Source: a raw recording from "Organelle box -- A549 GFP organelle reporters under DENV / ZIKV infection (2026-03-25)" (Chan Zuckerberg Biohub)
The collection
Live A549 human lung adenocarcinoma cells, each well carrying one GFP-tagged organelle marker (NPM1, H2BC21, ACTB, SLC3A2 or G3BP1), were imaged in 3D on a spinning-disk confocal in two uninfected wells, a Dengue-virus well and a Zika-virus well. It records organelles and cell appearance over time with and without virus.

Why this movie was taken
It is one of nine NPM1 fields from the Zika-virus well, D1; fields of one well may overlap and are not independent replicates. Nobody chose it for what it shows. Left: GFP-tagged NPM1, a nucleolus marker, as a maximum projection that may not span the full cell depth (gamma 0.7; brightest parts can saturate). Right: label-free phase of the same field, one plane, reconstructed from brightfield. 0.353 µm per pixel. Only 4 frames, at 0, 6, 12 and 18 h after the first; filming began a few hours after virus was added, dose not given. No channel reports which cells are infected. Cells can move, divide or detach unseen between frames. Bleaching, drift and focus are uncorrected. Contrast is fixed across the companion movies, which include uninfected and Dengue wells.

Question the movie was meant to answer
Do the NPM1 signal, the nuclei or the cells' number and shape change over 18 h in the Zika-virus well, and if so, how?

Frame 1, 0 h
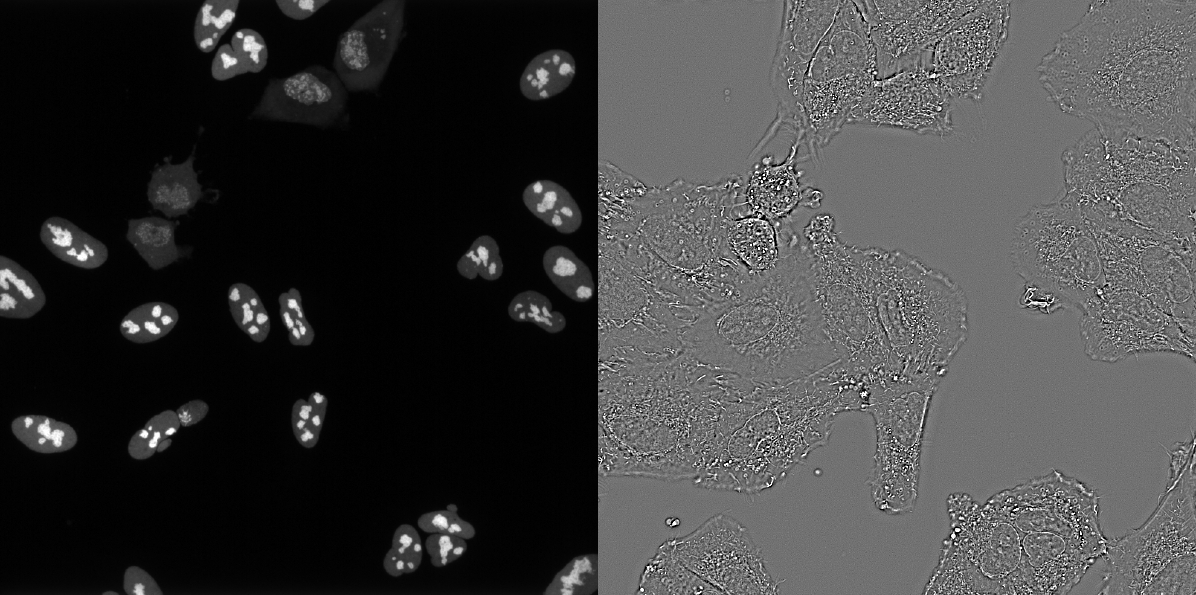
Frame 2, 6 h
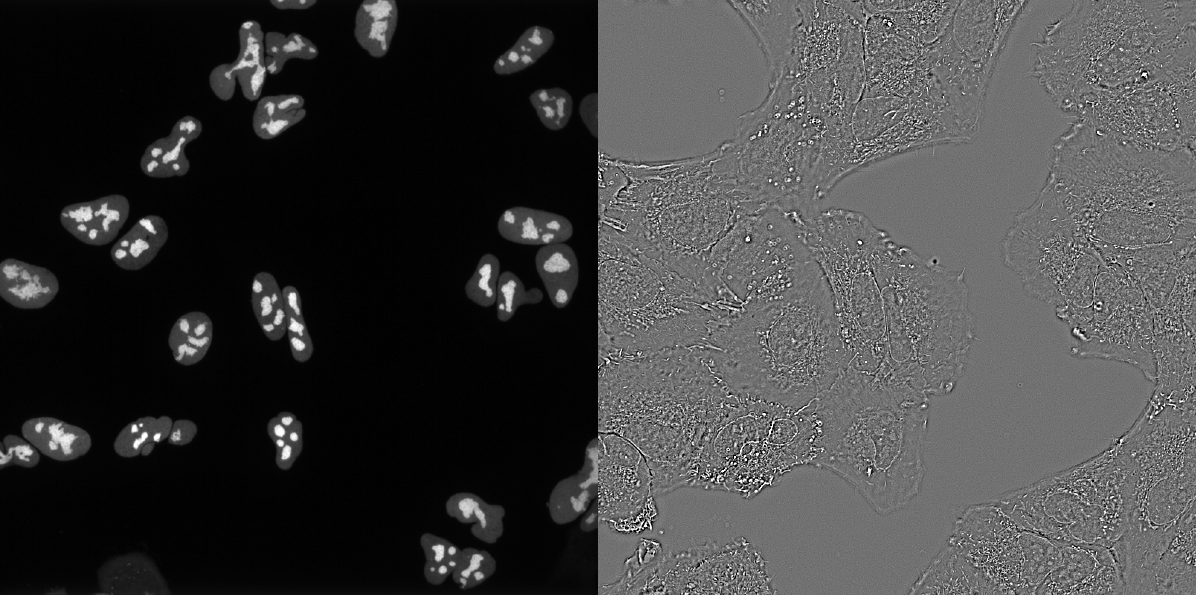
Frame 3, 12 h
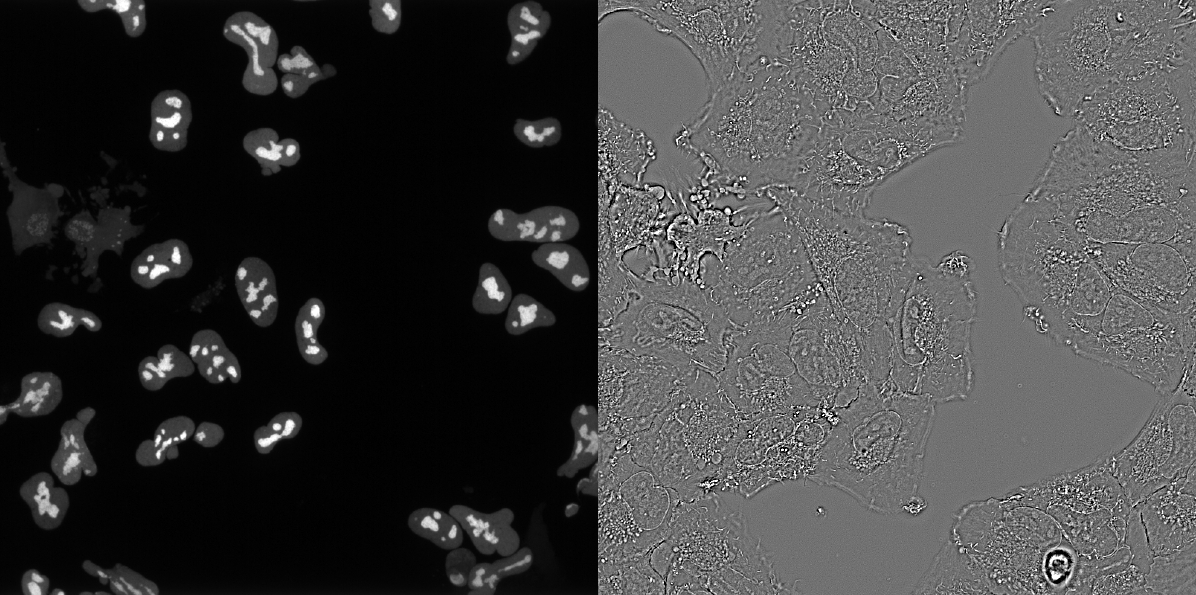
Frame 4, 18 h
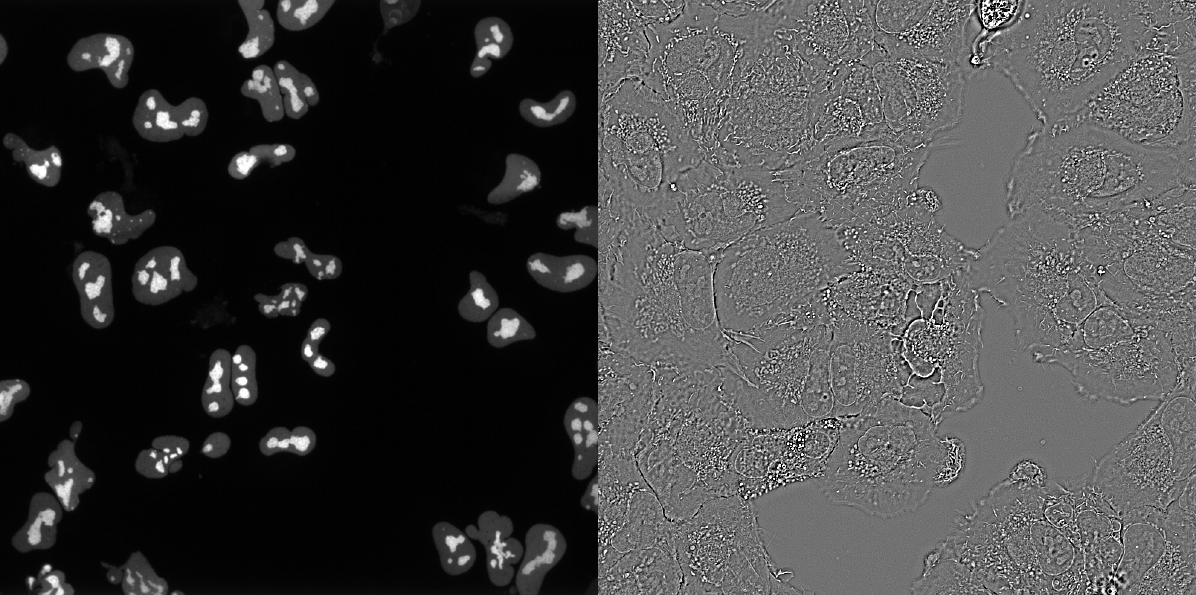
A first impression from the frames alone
Small NPM1 dots persist in side lobes of probable sister nuclei while the main lobes hold large nucleoli. Frames show: at 18 h two neighbouring nuclei each hold large NPM1 bodies in the main lobe, while a narrow or hooked side lobe carries only a scatter of small dots. Known: prenucleolar bodies normally give up their material to nucleoli forming on active rDNA. Inference: the lobe neck, or a lack of rDNA in the side lobe, may strand prenucleolar material. Nuclear shape would then control how completely nucleoli rebuild. The same arrangement in both probable sisters suggests it arose at their shared division. They may simply be in early G1, with fusion still under way.

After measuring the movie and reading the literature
Stray nucleolar dots, not trapped by nuclear lobes
In a Zika-virus well, a few nuclei (7 of 91 at 18 h) carry small dots of a nucleolus protein beside their large nucleoli, but the dots also sit in the main lobes and in smooth nuclei, including one that had not visibly divided, so a pinched nuclear shape is not needed to make them; whether the virus plays any part is untested.

When a human cell divides its nucleoli dissolve, and in the daughters NPM1 first gathers into small prenucleolar bodies before nucleoli re-form (established knowledge; review passages). The first reader saw two probable sister nuclei with large nucleoli in the main lobe and small dots in a side lobe, and suggested that the lobe had stranded unfinished material.

What could not be tested comes first: nothing marks infection, DNA or ribosomal genes, and 6 h gaps hide events. Cause is therefore untested.

The pattern is partly real. At 12 h two cells are leaving mitosis; at 18 h two lobed nuclei nearby, inferred daughters, are dotted. Neither side lobe holds a large nucleolus. The 4 and 9 bright dots face no dark equivalents. But the dots are not confined: 7 in 766 side-lobe pixels, 6 in 848 main-lobe pixels. Projection exaggerates the difference, since dots over or under a nucleolus are hidden.

A lobe is not required. In ZIKV_8, 2 of 2 nuclei of one neighbouring pair, recognisable in all frames and not visibly dividing, gain dots: the lower, a smooth oval, 0, 0, 1, 10; the upper, which has a small lobe, 0, 0, 0, 5. Edge sharpness is the same in the first and last frames, so focus is an unlikely cause; a changed z-range cannot be excluded. Across the three Zika fields at 18 h, dotted nuclei number 3 of 26, 2 of 30 and 3 of 35 from least to most convex.

Some results lean the other way. One bean-shaped ZIKV_8 nucleus has its brighter dots toward one end (7/599 vs 3/1034 px), and dot density rises weakly as convexity falls (p=0.063). A modest effect of shape stays possible.

Is it the virus? Nuclei with four or more net dots at 18 h are 7 of 91 in the Zika well, 0 of 50 uninfected and 0 of 46 Dengue (p=0.006), but at three or more the difference is borderline (p=0.053). Other detectors separated the wells poorly. Cells are not independent, the cut-off was chosen after looking, and there is one Zika well. Of the 7, three are probable new daughters, for which slow early-G1 rebuilding is the leading rival.

Zika is known to lower nucleolar NPM1 in neural progenitors (PMC5709411). Left as new is only the timed appearance of small NPM1 bodies in one undivided pair, infection unknown. The record has no paper.

Verdict: dots confirmed; confinement to side lobes not; lobe-stranding not supported; virus link unproven.

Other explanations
1) Ordinary unfinished nucleolar rebuilding in early G1: about 45% for the main sister pair. For: telophase-like at 12 h with cytoplasmic dots; both sisters dotted; a probable second pair follows a mitotic-looking cell in ZIKV_8; several dotted objects in other wells are mitotic-exit cells. Against: the 3 nuclei measured near an earlier 0 h telophase in this movie have 0, 0 and 1 dots >0.3 at 6 h, and 7 presumed uninfected daughters have 0-1; matching of daughters is by position. The time since mitosis within the 6 h gap is unknown. Cannot explain the undivided pair.
2) First reader's lobe-neck or missing-rDNA stranding: about 7%. For: no large nucleolus in side lobes; weak end bias in 1 ZIKV_8 nucleus; weak convexity trend (p=0.063). Against: dots in main parts, dots in smooth nuclei. rDNA not imaged.
3) Nucleolar stress, virus-linked or general, scattering NPM1 in interphase: about 35% for the sister pair, favoured for the undivided pair. Against: only 7 of 91 nuclei; large bright nucleoli remain; infection unknown; one well.
4) Projection, focus or noise: about 8%. Maximum projection could hide dots over nucleoli, exaggerating an empty-looking main lobe, and a changed z-range could bring dots in; the latter is not testable. Focus change is argued against by edge sharpness, noise by 10 bright vs 0 dark peaks.
5) Light damage or GFP level: about 5%. Nucleoplasm brightness does not predict dot density among Zika nuclei at 18 h (Spearman 0.06, p=0.59).

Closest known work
Nearest opened: PMC5709411 (passages). Same: Zika and NPM1, nucleolar disruption. Differs: about 40% lower nucleoplasm-normalised nucleolar NPM1 and smaller nucleolar territory in fixed, infection-marked rat neuroprogenitors; the passages read mention no scattered dots or lobes. What is left as new: only the timed appearance of small NPM1 bodies in 2 nuclei of one undivided pair, in live A549 cells of unknown infection.
PMC5023730 (opened, passages): review; nucleolus-derived foci and prenucleolar bodies are normal after mitosis. Differs: the passages read mention no lobed nuclei or virus.
PMC4032110 (opened, passages): Ki-67 loss perturbs B23/NPM1 in mitosis and nucleolar reassembly; foci vary between cell lines. Differs: knockdown in HeLa, no virus.
PMC12548426 (not opened; search text): Oropouche virus redistributes NPM1. Differs: another virus.
PMC10723795 (not opened; search text): drug-induced nucleolar stress states. Differs: drugs.

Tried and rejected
Detectors of checks were noisy or missed visible faint dots. A check gave Dengue frame 1 a high density (3.93 per 1000 px) and main frame 1 the highest (4.72), which speaks against a Zika-only or late-only rise; it counts granules in mitotic and low-contrast cells. A check gave >=4-dot nuclei only in Zika; a check (>=5) did not separate 0 h from 18 h cleanly. The uniform detector keeps a well difference at >=4 dots but only borderline at >=3. Dark peaks are often as common as bright ones in whole fields (e.g. ZIKV_0 6 h, 12 vs 15), so field dot densities were not used as evidence. A check's low cut-off picked nucleolar fringes and one mask failed; a check was a syntax error. Distance of dots from the nucleolus did not differ from random. ZIKV_1 daughters could not be matched.

